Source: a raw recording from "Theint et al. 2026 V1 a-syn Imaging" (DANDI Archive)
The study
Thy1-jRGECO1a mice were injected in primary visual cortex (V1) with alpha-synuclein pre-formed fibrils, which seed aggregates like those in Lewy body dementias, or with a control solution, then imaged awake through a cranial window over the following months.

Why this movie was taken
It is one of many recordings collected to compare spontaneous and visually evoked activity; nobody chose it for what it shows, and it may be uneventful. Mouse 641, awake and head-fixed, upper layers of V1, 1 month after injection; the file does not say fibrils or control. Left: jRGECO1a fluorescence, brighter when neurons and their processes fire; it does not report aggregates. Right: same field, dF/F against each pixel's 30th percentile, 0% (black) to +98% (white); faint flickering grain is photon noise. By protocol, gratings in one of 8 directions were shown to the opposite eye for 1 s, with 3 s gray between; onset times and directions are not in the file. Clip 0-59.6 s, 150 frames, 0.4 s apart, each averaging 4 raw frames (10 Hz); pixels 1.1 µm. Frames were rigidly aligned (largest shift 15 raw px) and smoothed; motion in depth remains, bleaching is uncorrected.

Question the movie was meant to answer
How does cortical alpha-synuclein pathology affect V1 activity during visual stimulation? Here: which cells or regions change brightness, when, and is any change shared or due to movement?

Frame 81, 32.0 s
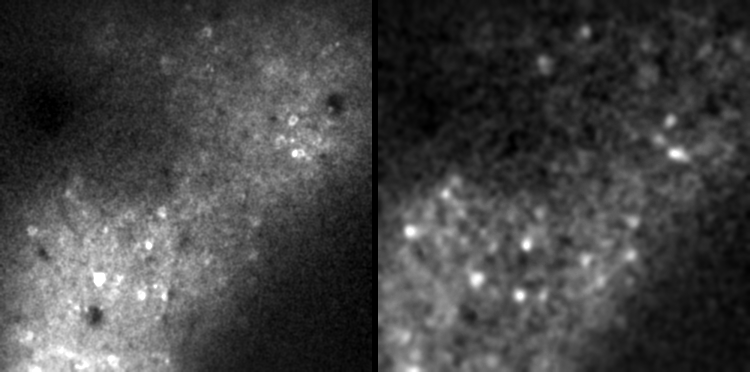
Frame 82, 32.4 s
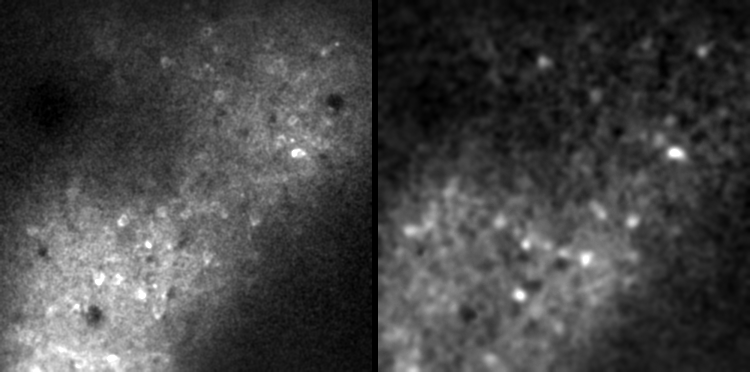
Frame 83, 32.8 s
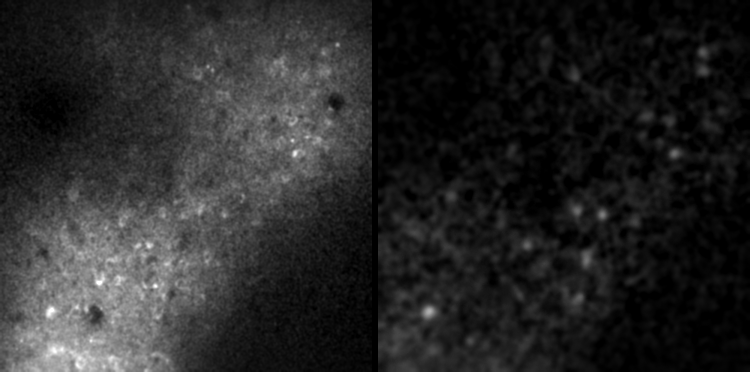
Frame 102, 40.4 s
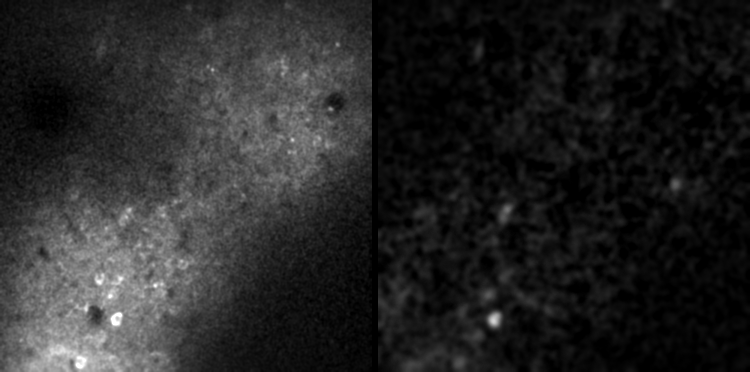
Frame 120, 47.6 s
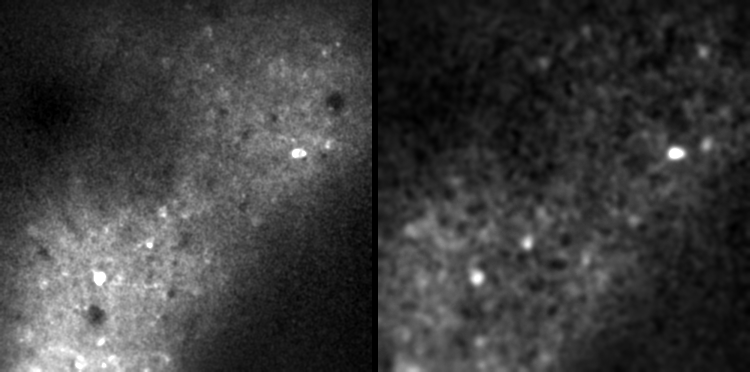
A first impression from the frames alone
Nearly the same constellation of somata lights up in two separate movement-linked events, 32.0-32.4 s and 47.6-48.0 s. Seen: the close-ups at 32.0-32.4 and 47.6-48.0 s show bright somata at matching places: the same ring-pair member, the inner soma, the flank-side margin soma, the outer-margin soma, an elongated cell at the upper edge and the distant soma. Part of the set (distant soma, elongated edge cell) was also up at 6.4-8.4 s. The notes treated several of these as one-off newcomers, and the summary singled out only the distant soma. Inference: either a fixed group of excitatory cells is recruited by running or arousal, or the brain moves to the same depth each time and the same off-plane cells enter focus. The distant and ring-pair cells show large rises that fade within a frame or two, which favours firing. Small dark gaps that appear in both events favour a repeated depth change. Both may be true.

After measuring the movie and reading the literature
Same visual neurons brighten on three movement-linked trials
In one awake mouse viewing moving stripes, an overlapping group of visual-cortex cells brightened on three of five response cycles that came with brain movement, probably because the cells fired, although a contribution from the brain shifting in focus cannot be ruled out.

The first reader saw that much the same cells light up at 32.0-32.4 s and 47.6-48.0 s. That holds: 13 of 148 soma-sized sites were active in both, of 25 and 19 active in each, about four times chance. It survives choosing sites without using the events, and a null that preserves how active every cell and trial is. The match is partial, since 12 of 25 and 6 of 19 are not shared, and the left ring-pair cell is bright at other times too. A third trial, at 6.8-8.0 s, shares 9 sites with both; the three trials correlate at 0.55-0.65.

The reader weighed firing against a depth change and left out the stimulus. Background fluorescence here beats every 3.97 s, as the grating protocol predicts; the rhythm appears in two of three other grating movies and neither spontaneous one. Both events fall at its peak.

What caused the recurrence is not shown. Five of 16 trials came with displacement of the image. The group was strong on three of these, weak on two and weak or absent on all 11 still trials. That fits an active animal, but also brain movement. Removing focus, shift and neuropil signals from all frames cut the three correlations to 0.08-0.23, which counts against a separate ensemble. Most of that loss came from neuropil, which is itself neural activity. When the weights were fitted without the two events compared, 0.39-0.49 remained, and with focus and shift alone 0.47-0.53.

A pure focus artefact is less likely. Small bright puncta keep about three quarters or more of their contrast in the event frames but lose about two thirds in the visibly displaced frames 79-80. Displaced frames 53, 115 and 117 resemble the group little, although frames 16 and 43 resemble it partly. Cells also rise at different moments.

Grating direction alone does not fit either. Patterns repeat 32 s apart here and in mouse 284, but not in the other two grating movies, and trials expected to share a direction with these events lack the group.

The favoured reading, at about 60%, is real firing of overlapping cells during movement-linked visual responses. Recurring V1 ensembles (PMC8376248) and stronger grating responses during locomotion (PMC5030095) are already in print. The source paper could not be opened, and treatment is unknown, so nothing here bears on alpha-synuclein.

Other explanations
A. REPEATED DEPTH SHIFT explains much of it (about 20%). For: group strength goes with displacement; residual texture outside somata also matches (81 vs 120 r=0.17, 99.9th percentile); some displaced frames away from the events partly resemble the group (frame 43 r=0.42, frame 16 r=0.47); one small dark hole was darker in both events. Against: equally or more displaced frames 53, 115 and 117 resemble it little (0.09, 0.29, 0.20); puncta largely retained; cells peak at different frames; pair-left-out regression leaves r=0.47-0.53 after puncta and shift. The puncta are assumed inert (max/median 1.14-1.26) and contrast cannot give the direction of a depth shift.

B. STIMULUS IDENTITY alone (about 15%). For: patterns repeat 8 trials (32 s) apart here (mean r 0.33, 7 pairs, p<0.001 to printed precision) and in mouse 284 (0.44), but not in mouse 649 (0.02) or mouse 641 at 3 months (0.08). Trials 8 and 12 are four apart: same axis if directions step evenly. Against: lag 4 not special here (p=0.31), trials 0 and 4 lack the group, trial 2 would be orthogonal. The direction order is not recorded.

C. SHARED BRIGHTENING. For: the neuropil regression result above; ensemble vs neuropil r=0.59 outside event 1. Against: frame 41 has equal neuropil but ensemble z only 0.3; removing the mean trial pattern leaves 0.53-0.62.

D. CHANCE (under 5%): margin-preserving null not reached with any of four site sets for the three-trial count.

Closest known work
Nearest: PMC8376248 (opened, passages). Layer 2/3 V1 ensembles recur in spontaneous and grating-evoked activity of awake mice for weeks, and neurons were related to locomotion. Same: the same cells recur together. Differs: GCaMP, one grating orientation, locomotion recorded. Left as new: only this instance in one jRGECO1a mouse of unknown treatment.

PMC5030095 (opened, passages): locomotion raises excitatory responses to gratings; 47% of excitatory cells locomotion-responsive during visual stimulation, 28% in darkness. Same: movement-linked rise in a subset. Differs: measured running, many trials.

PMC13082715 (opened, passages): locomotion alters responses to specific stimuli. Same: the suspected state-by-stimulus effect. Differs: measured speed, large public data.

PMC7318612 (opened, passages): axial motion affects sub-micron boutons strongly, roughly 10 µm somata little over a few microns. Bears on rival A, not on ensembles.

PMC8643497 (not opened, seen): cortical circuit dysfunction after striatal synuclein seeding.

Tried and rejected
Dark-hole contrast as focus measure: inconsistent. Recovering the rigid shift already applied: no usable signal. One frame pair as proof: not significant after search. Texture as a clean depth test: ambiguous. Orientation axis as full explanation: fits mouse 284, not this triple. Lag-80 test on frames: p=0.48 here, so the 32-s cycle in this movie rests on the trial-averaged test. Full-nuisance regression over all frames: removes most of the recurrence; not a fair depth test since neuropil is activity and the events themselves set the weights, but reported as adverse.

PROCESSING. Rigid alignment, 4-frame averaging and smoothing cannot by themselves make the same cells bright 16 s apart, but averaging blurs fast motion and hides within-0.4-s order, residual depth motion is uncorrected, and bright cells may clip. The 60-s excerpt gives only 16 trials, with the first cut at its start. The reader's right panel is referred to a per-pixel percentile; I used the left panel, so that step did not create the overlap.

